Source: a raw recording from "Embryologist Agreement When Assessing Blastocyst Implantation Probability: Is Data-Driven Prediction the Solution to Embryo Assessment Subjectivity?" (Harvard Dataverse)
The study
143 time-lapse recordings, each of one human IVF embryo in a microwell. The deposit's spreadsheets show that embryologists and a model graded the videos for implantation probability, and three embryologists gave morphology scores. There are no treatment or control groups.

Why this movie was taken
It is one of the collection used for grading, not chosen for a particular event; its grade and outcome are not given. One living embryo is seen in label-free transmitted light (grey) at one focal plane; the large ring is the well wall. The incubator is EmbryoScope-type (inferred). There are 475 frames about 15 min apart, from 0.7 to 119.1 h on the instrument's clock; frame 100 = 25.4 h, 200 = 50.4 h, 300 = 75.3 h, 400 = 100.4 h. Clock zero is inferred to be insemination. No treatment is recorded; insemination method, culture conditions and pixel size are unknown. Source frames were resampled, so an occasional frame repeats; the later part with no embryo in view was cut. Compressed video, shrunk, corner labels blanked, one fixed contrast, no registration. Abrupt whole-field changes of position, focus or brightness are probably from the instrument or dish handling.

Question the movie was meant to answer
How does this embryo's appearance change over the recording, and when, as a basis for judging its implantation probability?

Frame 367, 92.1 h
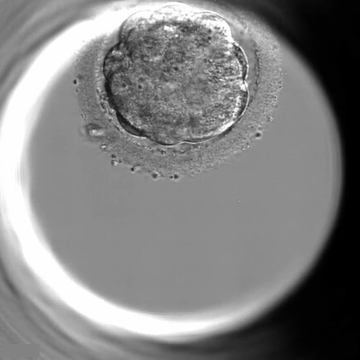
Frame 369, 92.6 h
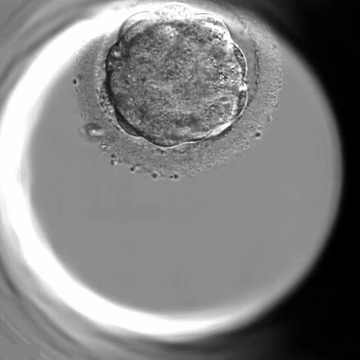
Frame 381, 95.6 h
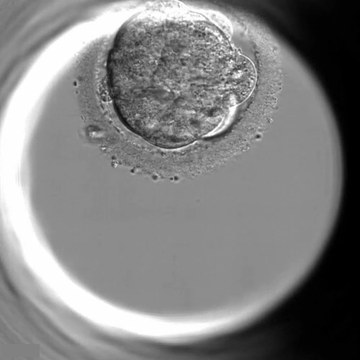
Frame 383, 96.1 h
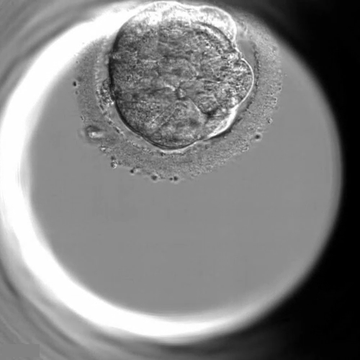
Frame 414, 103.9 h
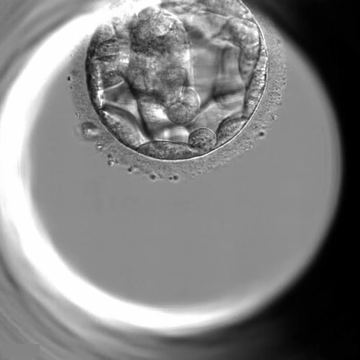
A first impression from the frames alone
Cavitation starts, is reversed, then restarts: the morula loosens, opens small inner spaces, closes them, and only then cavitates lastingly. Seen: the morula loosens from about 94.6 h and inner borders meet at a refractile spot by 96.1 h. Small clear pockets open there by 97.4 h and are gone by 98.9 h, when the mass is narrower. Spaces reopen by 100.1 h, and by 102.1 h many fluid chambers are separated by stretched cells. Known from mouse: pressurised fluid can open many small spaces at cell contacts, which coarsen into one lumen. Inference: the first cavitation attempt may have failed because the outer seal was breached while surface cells rounded or contracted, and the second succeeded once they had respread. A false start of this kind would separate starting fluid transport from holding a seal, and a single 'start of blastulation' time would hide it.

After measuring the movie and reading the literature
Embryo's first fluid spaces close, then reopen
In one human embryo, small clear spaces between the cells opened, largely vanished from the imaged plane within about 15 minutes, and reopened about an hour later, before the lasting fluid cavity formed.

What could not be tested comes first: there is one focal plane, the top of the embryo is saturated, and nothing marks fluid or the outer seal. So closing is seen in this plane; loss of fluid is inferred.

Before a human embryo becomes a hollow blastocyst, fluid must collect between its cells and an outer layer must hold it. In one of four embryos examined, this appears to start, fall back and start again. The morula is compact at about 91.6 h and then loosens. From 97 h clear spaces open where inner cells meet, and by 98.1-98.4 h they lie between rounded inner cells and flattened outer ones. One frame later many are gone: the dark-space fraction falls from 0.20 to 0.14 and coarse contrast from 21.0 to 15.5. Both recover by 100.4 h. This is the largest fall under all nine settings tried, but the left half of the window scarcely changes, so it is not shown for the whole morula. Focus, position and repeated frames do not explain it. The lower-left outline retracts by 9 pixels, while the left edge had moved mostly beforehand.

One of three other embryos shows a similar but weaker closing by eye. Its measured falls overlap those in an embryo where I see no clear reversal, so it is a candidate, not a replicate. The fourth embryo opens steadily.

The best reading, at about 60%, is a miniature collapse: fluid escapes through a leaking or contracting outer layer and is pumped back. Cells moving into the plane is the main rival, about 25%. The idea that a rounding surface cell breached the seal is weak. A bottom cell bulges one frame before the loss, but an earlier bulge in the same embryo accompanies opening, and the second embryo has closings with and without an evident bulge.

Collapse is well known in human time-lapse. The nearest paper opened reports that, of 3288 blastocysts, 5.6% collapsed only before the full blastocyst stage and 3.1% both before and after. Another ascribes contractions to weak tight junctions and places them from the early blastocyst onward. A common half-separation criterion would probably miss this event, and theory allows small lumens to collapse together. What remains new is one description at an earlier, many-spaces stage. The record does not mention it; the source paper could not be read. Other focal planes would be the first decisive test.

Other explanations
(a) Cells rearrange and fill the focal plane while spaces persist elsewhere: about 25%. For: cell outlines change greatly from 392 to 394, the fall is regional, and only one plane exists. Against: the outline retracts at the same time; open spaces just out of plane should still lens light. (b) Gaps made by cells rounding for division, closed by recompaction, with no pumped fluid: about 12%. For: loosening from 94.6 h and bulging surface cells. Against: continuous outer contour while interior spaces open. (c) Focus, drift or repeated frames: under 3%. Outer-cell contraction and a seal failure both fit the favoured collapse and cannot be separated.

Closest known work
Nearest: PMC11247853 (opened, passages), time-lapse of 3288 biopsied human blastocysts; 5.6% collapsed only before full blastocyst formation (tB), 3.1% before and after, measured as loss of cavity area; overall collapse rate after start of blastulation 28.1%. Same: early loss and regain of fluid space. Left as new: only a description of a reversal at the many-small-spaces stage, not described in the passages read. PMC6993166 (opened, passages): contractions occur 'only from the early blastocyst stage forward' and are attributed to fluid leaving through weak tight junctions; same proposed mechanism, slightly later stage. PMC10546075 (opened, passages): review; usual criterion is at least 50% separation of trophectoderm from zona; mechanism unclear. PMC6993169 (opened, passages): collapse is over 50% volume loss, likely to miss this. PMC8445475 (opened, passages): theory of microlumens, which can collapse together when pumping is low; no human time-lapse.

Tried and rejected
Smooth-patch fraction did not track the spaces. Fine texture is flat through the event, arguing against defocus. Automated lower-right edge and late lower-left edge jump between structures and were not relied on. Whole-area measurement rejected (saturated rim). 'Whole morula' rejected by the left-half result, and the PBWF_1082 number weakened by the GEOQ_374 comparison. Link between bulging cell and closing lowered after the bulge check. Searches on early cavitation and human multi-cavity collapse found no closer report.
Could image processing have made it? There is no projection or averaging. The single plane can hide spaces elsewhere and is the main limit. Resampling and compression cannot readily create it: no near-duplicate frames, stable debris sharpness and a change lasting several frames; timing is good only to about one frame.

